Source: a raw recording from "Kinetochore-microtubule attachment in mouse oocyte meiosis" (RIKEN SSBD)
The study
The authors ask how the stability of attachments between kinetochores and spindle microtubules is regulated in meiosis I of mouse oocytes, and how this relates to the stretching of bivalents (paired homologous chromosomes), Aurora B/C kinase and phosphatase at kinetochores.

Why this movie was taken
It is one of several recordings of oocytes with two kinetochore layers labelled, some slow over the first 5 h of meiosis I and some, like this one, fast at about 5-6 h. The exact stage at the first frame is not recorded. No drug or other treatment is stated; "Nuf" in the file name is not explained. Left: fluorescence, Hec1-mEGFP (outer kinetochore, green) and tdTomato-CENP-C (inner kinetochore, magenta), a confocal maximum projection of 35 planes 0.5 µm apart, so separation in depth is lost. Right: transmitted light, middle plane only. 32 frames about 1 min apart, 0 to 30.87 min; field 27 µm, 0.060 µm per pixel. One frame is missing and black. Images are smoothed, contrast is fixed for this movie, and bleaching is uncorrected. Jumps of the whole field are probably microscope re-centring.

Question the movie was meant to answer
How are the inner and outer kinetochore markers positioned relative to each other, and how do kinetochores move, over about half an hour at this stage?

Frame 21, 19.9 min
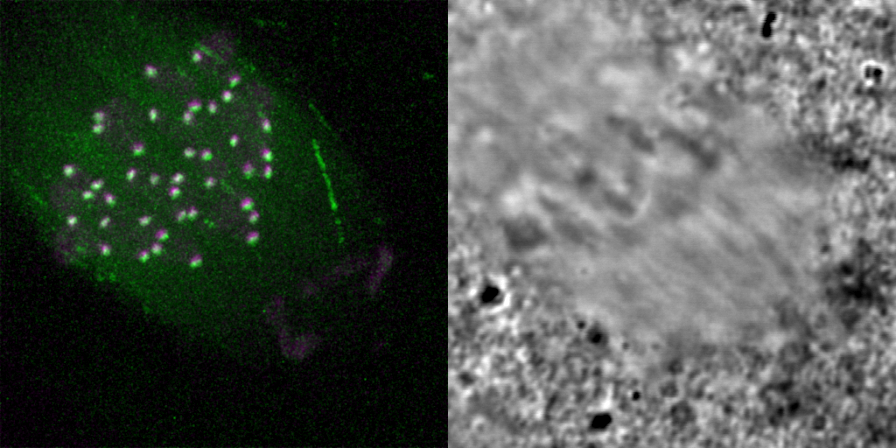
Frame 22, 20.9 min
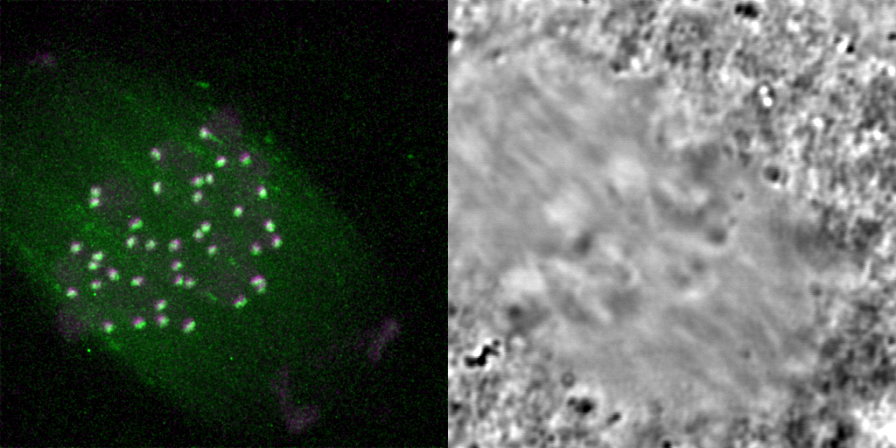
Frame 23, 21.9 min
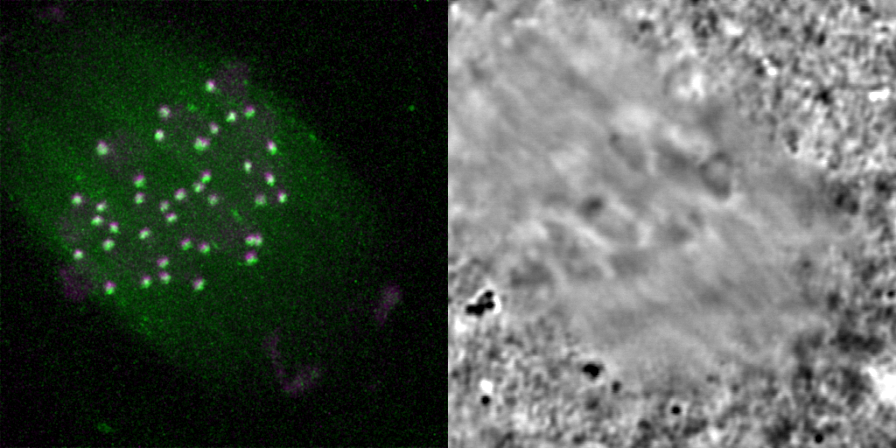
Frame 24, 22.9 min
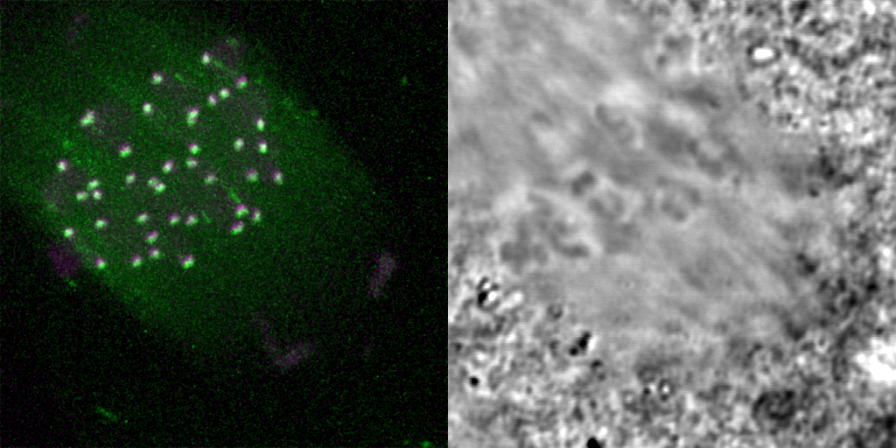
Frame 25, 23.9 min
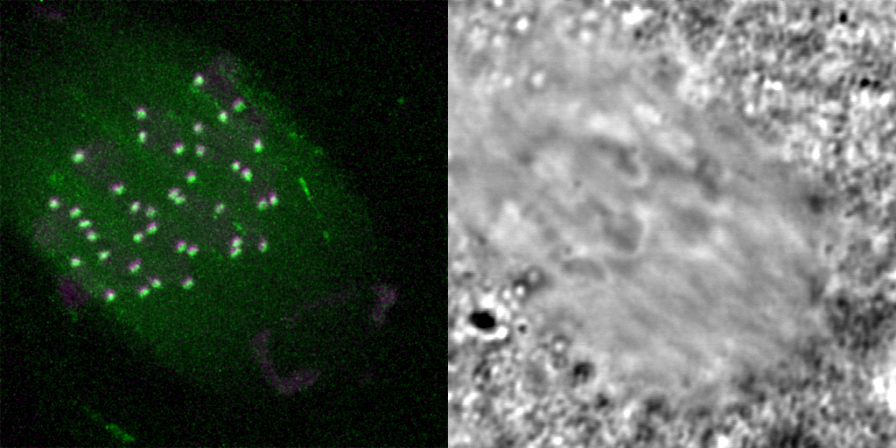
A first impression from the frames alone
CENP-C-channel material forms an open ring around the broad pole, with patches at the other pole. Seen: patches joined by fainter material form an angular open arc about 7–8 µm across at 0–4, 9, 19.9–20.9 and 23.9–28.9 min. It keeps its shape, moves with the spindle and swings with it. An elongated patch beside the opposite pole is strong when the arc is weak (16.9–18.9 min). Known: acentriolar organizing centres sit at broad poles in mouse oocytes. Inference: this may be an MTOC ring or its associated condensate labelled by tdTomato-CENP-C or by tdTomato itself. An inner kinetochore protein at acentriolar poles would be unexpected, so bleed-through, autofluorescence or tag aggregation must be excluded first.

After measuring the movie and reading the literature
Tagged chromosome-anchor protein also marks the spindle poles
In mouse egg cells, the red channel meant to show where chromosomes attach to the spindle also shows patches at the spindle ends (clear in 2 of 3 later-stage cells, an open ring in one), possibly pole-organizing material carrying surplus tagged protein, but no pole marker or tag-only control exists to prove it.

Three needed tests cannot be run here: a pole marker, tdTomato alone, and unlabelled oocytes at the same stage. What follows is therefore a confirmed observation with an unproven identity.

Mouse oocytes build spindles without centrioles; microtubule-organizing patches gather at two broad poles. The red marker in this movie, tdTomato-CENP-C, should mark inner kinetochores. It also shows an open ring at one pole and patches at the other. The ring recurs with the same shape, spans about 8-9.7 µm in most frames, and moves with the spindle.

Polar, kinetochore-free red patches are clear in 2 of 3 fast oocytes, the main one and L8. The third, L26, is ambiguous because some patches adjoin polar bivalents. A ring is seen in 1 of 3. In slow movie L22, patches appear faintly once the spindle is bipolar. L21 is not clearly bipolar and shows little. L10 shows no label and no patches, but it drifts and is a weak control.

The images are maximum projections of a limited stack. Projection can flatten separate patches at different depths into an apparent ring, and tilt, stage shift or lateral cropping can make parts vanish; the two poles' visible areas are anticorrelated (rho -0.72). Projection cannot create the signal itself, but ring shape in three dimensions is untested.

Green bleed-through is excluded, as bright green fibres give almost no red. Autofluorescence is less likely but open. Patches dim roughly with chromatin and kinetochores (main 0.52, 0.49 and 0.44 of start), yet slightly less than chromatin in 3 of 3, and they carry extra green (G/R 0.25-0.44). The patch/chromatin ratio also wanders from 0.95 to 1.31 in the main movie.

The same construct coats whole chromosomes, so surplus protein outside kinetochores is visible in these cells. The best explanation, about 60%, is MTOC material carrying the overexpressed fusion or its tag. Published MTOCs match in place and timing (PMC4501430; PMC12457643), and are described as ring-like (PMC10645078). That untagged CENP-C does this is about 15%.

The source paper was not accessible; its abstract does not mention poles. A limited open search found no CENP-C on oocyte MTOCs. The nearest paper opened reports CENP-V, an unrelated protein, on chromosomes and MTOCs (PMC8586017). What is left as new is the polar tdTomato-CENP-C signal, useful mainly as a caution about this marker.

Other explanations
1. Autofluorescence of polar organelles (about 0.15). For: green excess in patches in 3 of 3 fast oocytes; patches dim slightly less than chromatin. Against: similar overall dimming; absent from L10 (weak control) and from early L22. Test: uninjected oocytes at 5-6 h; cannot be run here.
2. The tdTomato tag, or cleaved/aggregated fusion, goes to MTOCs with nothing specific to CENP-C (about 0.30, inside the 0.60 main explanation). Test: tdTomato alone; cannot be run.
3. Fusion on some other polar structure, membrane or condensate (about 0.10). Test: pericentrin or CEP192 co-label; cannot be run.
4. An unlisted red construct (about 0.08). For: whole chromatin red, patch about equal to chromatin. Against: the record names only tdTomato-CENP-C; chromatin signal falls over hours. Test: full Methods; not accessible.
5. Chromatin at the poles (about 0.05 for main and L8, higher for L26). Against: no kinetochore pair on the arc; ribbon shape.
6. Green bleed-through (<0.02): red-negative green fibres in the three fast movies and L22/L21.
7. Projection or display artefact as the source (<0.02); it does affect shape and visibility.

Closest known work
Nearest, PMC8586017 (opened): CENP-V-GFP in mouse oocytes lies on whole chromosomes and on gamma-tubulin-positive MTOCs, then at poles. Same: centromere-named protein, injected tagged construct, chromosome coat plus MTOC pool. Different: unrelated microtubule-associated protein, with an MTOC marker. Left as new: red-tagged CENP-C signal at the poles, without a marker.
PMC10645078 (opened): ring-like aMTOCs named in the abstract; no CENP-C at poles in passages read.
PMC4501430 (opened): Cep192 MTOCs fragment, then merge at two poles; no CENP-C.
PMC12457643 (opened): same laboratory, CEP192 at poles; no CENP-C passage returned.
PMC7253481 (opened): same laboratory, tdTomato-CENP-C 0.7 pg; no polar label in passages read.
PMC12056248 (opened): cites HEC1 phosphorylation as restricting aMTOCs to poles; not CENP-C.
PMC7868151 (opened): antibody to CENP-C in oocytes; no pole passage returned.
PMC3030593 (abstract only): dynein carries kinetochore components to poles in another system.
Figures of these papers were not viewed.

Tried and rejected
Green bleed-through: rejected by red-negative green fibres. Bleaching as the cause of the arc's disappearance: rejected, it returns in frames 21-30. Simple chromatin for the main arc: disfavoured, no kinetochore pair. Matching object in transmitted light: none clear, but only one middle plane is shown. Comparing absolute brightness between movies: dropped, contrast is set per movie. Matched bleaching as proof of tdTomato: weakened, since patches dim slightly less than chromatin in 3 of 3 fast movies.

